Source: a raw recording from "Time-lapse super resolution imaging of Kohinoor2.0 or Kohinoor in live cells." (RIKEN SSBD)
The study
The authors image live cells expressing the photoswitchable green fluorescent protein Kohinoor or its engineered variant Kohinoor2.0 by SPoD-OnSPAN, which computes super-resolved images from polarization-modulated exposures at about 1 W/cm2.

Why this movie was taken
It is one of eight short actin series comparing the two proteins, four cells each, chosen for similar mCherry expression. This is a Kohinoor (reference) cell: live COS7 expressing mCherry-P2A-LifeAct-Kohinoor. Greyscale is reconstructed LifeAct-Kohinoor on actin filaments; mCherry is not shown. No drug or stimulus is recorded. Excitation and on-switching are at 488 nm, off-switching at 405 nm. Each image is computed from 18 exposures taken in 6 s. The cell was imaged every 3 min, but only selected time points are kept; the 5 frames are inferred, not stamped, to be at 0, 1, 2, 3 and 4 h. Two early images were left out. Single filaments cannot be reliably followed across the gaps. The field is 10.2 µm wide (0.02 µm per pixel), part of a cell. Contrast is fixed (gamma 0.55) across all eight cells, without added bleach or drift correction, so brightness can reflect bleaching or focus as well as actin. Stationary bright specks may be camera artefacts.

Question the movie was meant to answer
How do the LifeAct-Kohinoor signal and the visible actin network compare between time points during repeated super-resolution imaging?

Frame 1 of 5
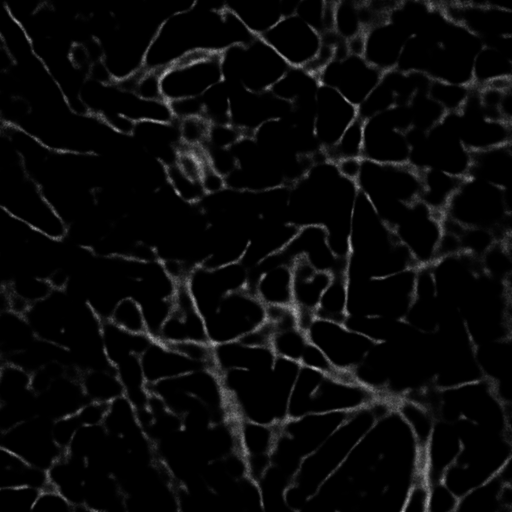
The COS7 cell holds an interconnected actin network in this patch, with no cell edge in view. LifeAct, a short peptide that binds F-actin reversibly, carries Kohinoor onto the filaments, so signal reports labelled actin in focus weighted by how many Kohinoor molecules are still fluorescent and switchable. Thin strands, probably small bundles rather than single filaments, join at branched nodes around open meshes of roughly 0.5 to 1.5 µm. Thicker bundles taper and splay into finer strands, and several converge on a star-shaped node, an arrangement that could transmit tension, although myosin and crosslinkers are not labelled; in HeLa cells, cortical actin stars depend mainly on Arp2/3 nucleation rather than myosin [PMC5316839]. Some strands curl or end abruptly; these may be real ends, or actin that leaves focus or falls below what the reconstruction retains.

In other cells, cortical actin typically turns over within tens of seconds [PMC6080608], so its molecules should be replaced many times in an hour. That does not require the pattern to change, because new filaments can rebuild the same bundle or node. LifeAct also stays bound for less than a second [PMC7842966], so unbleached probe and newly made protein can partly replace damaged molecules. The experiment tests whether Kohinoor survives repeated 488 nm on-switching and 405 nm off-switching well enough to keep revealing actin. At this starting point, both fine strands and bundles are well resolved, giving the baseline for later loss or remodelling.

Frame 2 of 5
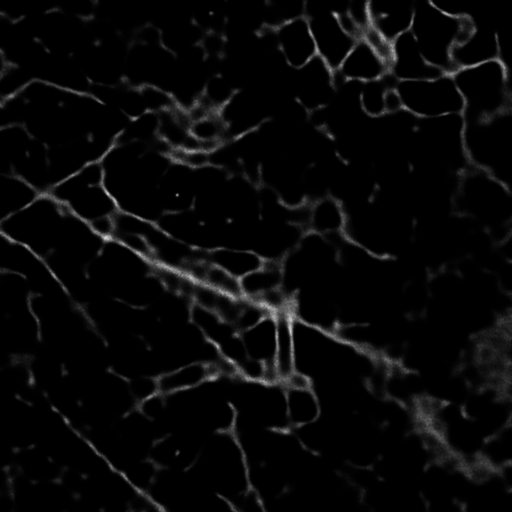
Over roughly an hour, the cell has rearranged most of the visible actin in this patch. One possible holdover is part of the bundle that fed the star-shaped node: a tapering bundle of the same slope and width now lies about 0.8 µm away, but the spokes that radiated from the node are gone. It is the tail of a bundle about 8 µm long that now runs through the middle, flanked by small meshes. Part-way along it, two parallel struts of about 1.2 µm link it to another bundle. A compact mesh of closed loops fills one corner, while elsewhere the network is sparser, with wider gaps and short isolated fragments. Filament turnover combined with crosslinking or myosin pulling could gather strands into such bundles, as myosin pulses do in the cortex of U2OS cells [PMC7877910]. If the holdover is real, the cell or stage shifted by under a micrometre, too little alone to explain the new pattern; a focus shift could still bring other actin into view, and one hour is too coarse to separate these. The hazy patches toward one side may be dense, unresolved mesh or actin slightly out of focus.

The main bundle is brighter than the strands of the first image, and some fine strands remain sharp, so enough Kohinoor still switches to reveal actin. Bleaching may nevertheless have pushed the weakest strands below detection.

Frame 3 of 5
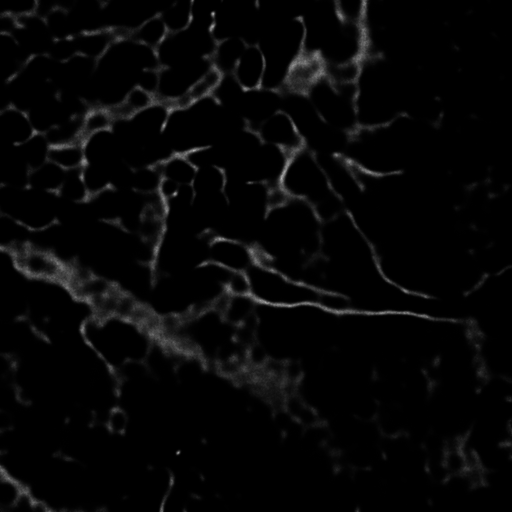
By about two hours, the cell again shows a different actin arrangement in this patch: the bright central bundle and its paired struts are gone. A porous, diffuse band about 7 µm long now runs in roughly the same direction. The old bundle may have loosened into crosslinked mesh, but the hourly gap cannot show this, and drift could have brought in other cortex. Sharp strands beside the band argue against defocus of the whole field, although the band itself could lie at a different height.

Elsewhere, the network forms small closed meshes joined by thickened nodes, while a smooth strand extends about 4 µm from a branched node, probably a bundle held fairly straight by stiffness or tension. Much of the opposite side holds only faint fragments.

The strongest actin is dimmer than the previous bundle, consistent with Kohinoor bleaching but also with less densely bundled or out-of-focus actin. Enough probe still switches to resolve fine strands.

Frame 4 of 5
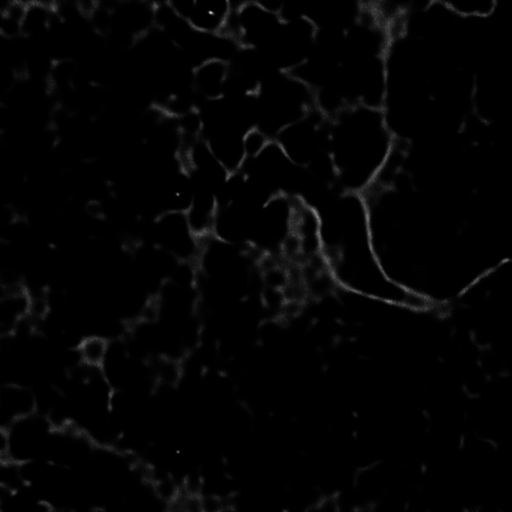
By about three hours, the cell shows much less connected actin in this patch: most of the meshes and the long porous band of the last image are gone, leaving broken loops, scattered fragments, a porous patch and a beaded band in one corner. The clearest structures are two curved bundles, each over 4 µm long, that converge where a third strand begins. This site seems to have persisted. About 1.5 µm of one bundle follows the curve of a strand seen an hour ago to within about 0.05 µm, and the third strand keeps its place to within roughly 0.1 µm, although farther from the junction the bundle takes a new path. The junction may therefore be a longer-lived anchoring or crosslinking site, while actin around it was rearranged; identity still cannot be proven across the gap. The bundles' smooth bends suggest they are not pulled taut along their whole length.

LifeAct-Kohinoor is dimmer overall, and these bundles are weaker than the strongest strand an hour ago. Yet the stretch that kept its position has brightened by roughly a quarter, and the third strand several-fold. Bleaching cannot do that, so more actin probably gathered there or it came into better focus. Roughly 60 imaging rounds should have bleached some probe, and bleaching would erase thin strands first because they carry fewer molecules, making intact mesh look fragmented. Genuine disassembly or a focus change could look the same, but the fixed junction and sharp bundles argue against large sideways drift and whole-field defocus. Kohinoor still reveals bundles, but missing fine mesh cannot be read as lost actin.

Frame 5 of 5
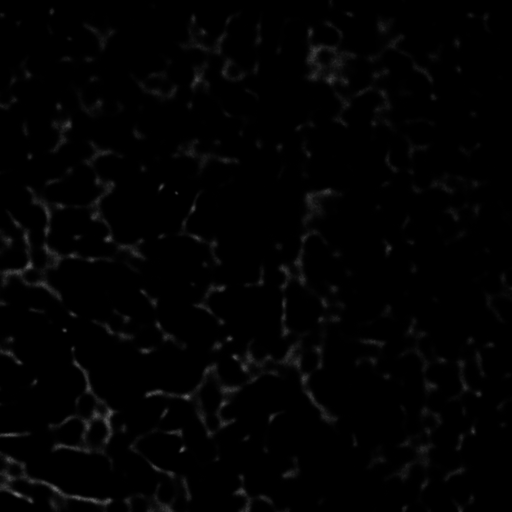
By about four hours, the cell no longer shows the two long curved bundles or their junction in this patch. The possible lasting anchor therefore either came apart, left the view or fell out of focus; bleaching alone is less likely to hide it, because similarly thin actin is still detected elsewhere. On one side, where actin was sparse an hour ago, a connected network now encloses meshes of roughly 0.5 to 1.5 µm, with a short bundle about 2 µm long below it. A second branched network has appeared toward the middle, in an area that was almost empty. Bleaching alone cannot make strands appear, so the cell probably rebuilt or moved cortical actin here, though drift or refocus could also have brought it in.

LifeAct-Kohinoor is now dim throughout, with total displayed signal roughly an eighth of the first image, and many strands break into beads and fragments, as expected when too few switchable molecules remain to trace a filament continuously. The loss of bright bundles contributes too, so the dimming is not a pure measure of bleaching. After about 80 imaging rounds, Kohinoor still reveals local mesh, but with less signal and continuity than at the start. Isolated fragments cannot be taken as severed actin.

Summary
Actin filaments in this COS7 cell join into strands, bundles and branched nodes. LifeAct-Kohinoor shows them as long as enough bound probe still fluoresces and switches. At the start, fine strands, thick bundles and a star-shaped node form a well-connected network. By about 1 h most of the arrangement differs: a bright bundle about 8 µm long crosses the patch amid sparser actin, and its tail may be a shifted remnant of a bundle at the first node. By 2 h that bundle is gone, and a porous band lies in roughly the same direction beside small meshes and long, smooth strands. By 3 h fine mesh is sparse, but two curved bundles converge near a third strand; part of one bundle and the third strand lie where strands lay an hour earlier, now brighter. By 4 h these are absent, while dim, beaded mesh occupies areas that were sparse before. In other cells, cortical actin turns over within tens of seconds [PMC6080608], so remodelling is plausible, although turnover can also rebuild the same pattern. Drift and focus shifts could also change the view, and bleaching probably explains part of the signal loss.

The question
The movie answers this partly. Visible actin organization differs at every time point, with only local carry-over. Total displayed signal, corrected for gamma, falls to roughly 93, 62, 24 and 13% of the start at 1, 2, 3 and 4 h. Individual structures do not follow that fall: the main bundle at 1 h is brighter than strands at 0 h, and a strand kept from 2 to 3 h brightens. The brightest structures overall are dimmer at 2 h, dimmer again at 3 h, and weakest at 4 h. Continuity drops at each step, and most clearly in the last two images, although some bundles or mesh remain visible. The direction is clear; the cause is not, because bleaching, switching fatigue, focus and real actin change are mixed. Two other Kohinoor cells ended at about 10% and 45% of their starting signal, and two Kohinoor2.0 cells at about 64% and 68%. So decline varies widely between Kohinoor cells, and this cell is among the stronger losses. Without the mCherry channel or a fixed-cell control, this movie cannot measure photostability, and it cannot rank the two proteins alone.

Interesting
First, a stretch of strand about 1.5 µm long keeps its path to within about 0.05 µm from 2 to 3 h, and a short strand beyond its end keeps its place to within roughly 0.1 µm. Both brighten while most actin around them changes. This could mark a stable adhesion or crosslinking site that gathers actin. Confidence is moderate that the site persisted and low about what it is; the 3-min images, with paxillin and alpha-actinin labelled, would test it.

Second, the porous band at 2 h follows roughly the direction of the 1 h bundle. A bundle may have loosened into mesh, or the cell may have kept a preferred tension axis. Confidence is low, since drift could align different actin. Intermediate images, a myosin II label and blebbistatin would test this.

Third, closed rings a few tenths of a micrometre across appear at every time point, most often at 0 and 1 h and rarely at 4 h. They may be small cortical meshes or actin around vesicles or membrane invaginations. In HeLa cells, free-standing actin vortices of about 0.5 µm form through Arp2/3 [PMC5316839], but most rings here are joined to other strands. I am fairly sure the shapes are present, but unsure of their identity or whether reconstruction sharpens them. Membrane and endosome markers, plus phalloidin imaged by another super-resolution method, would help.

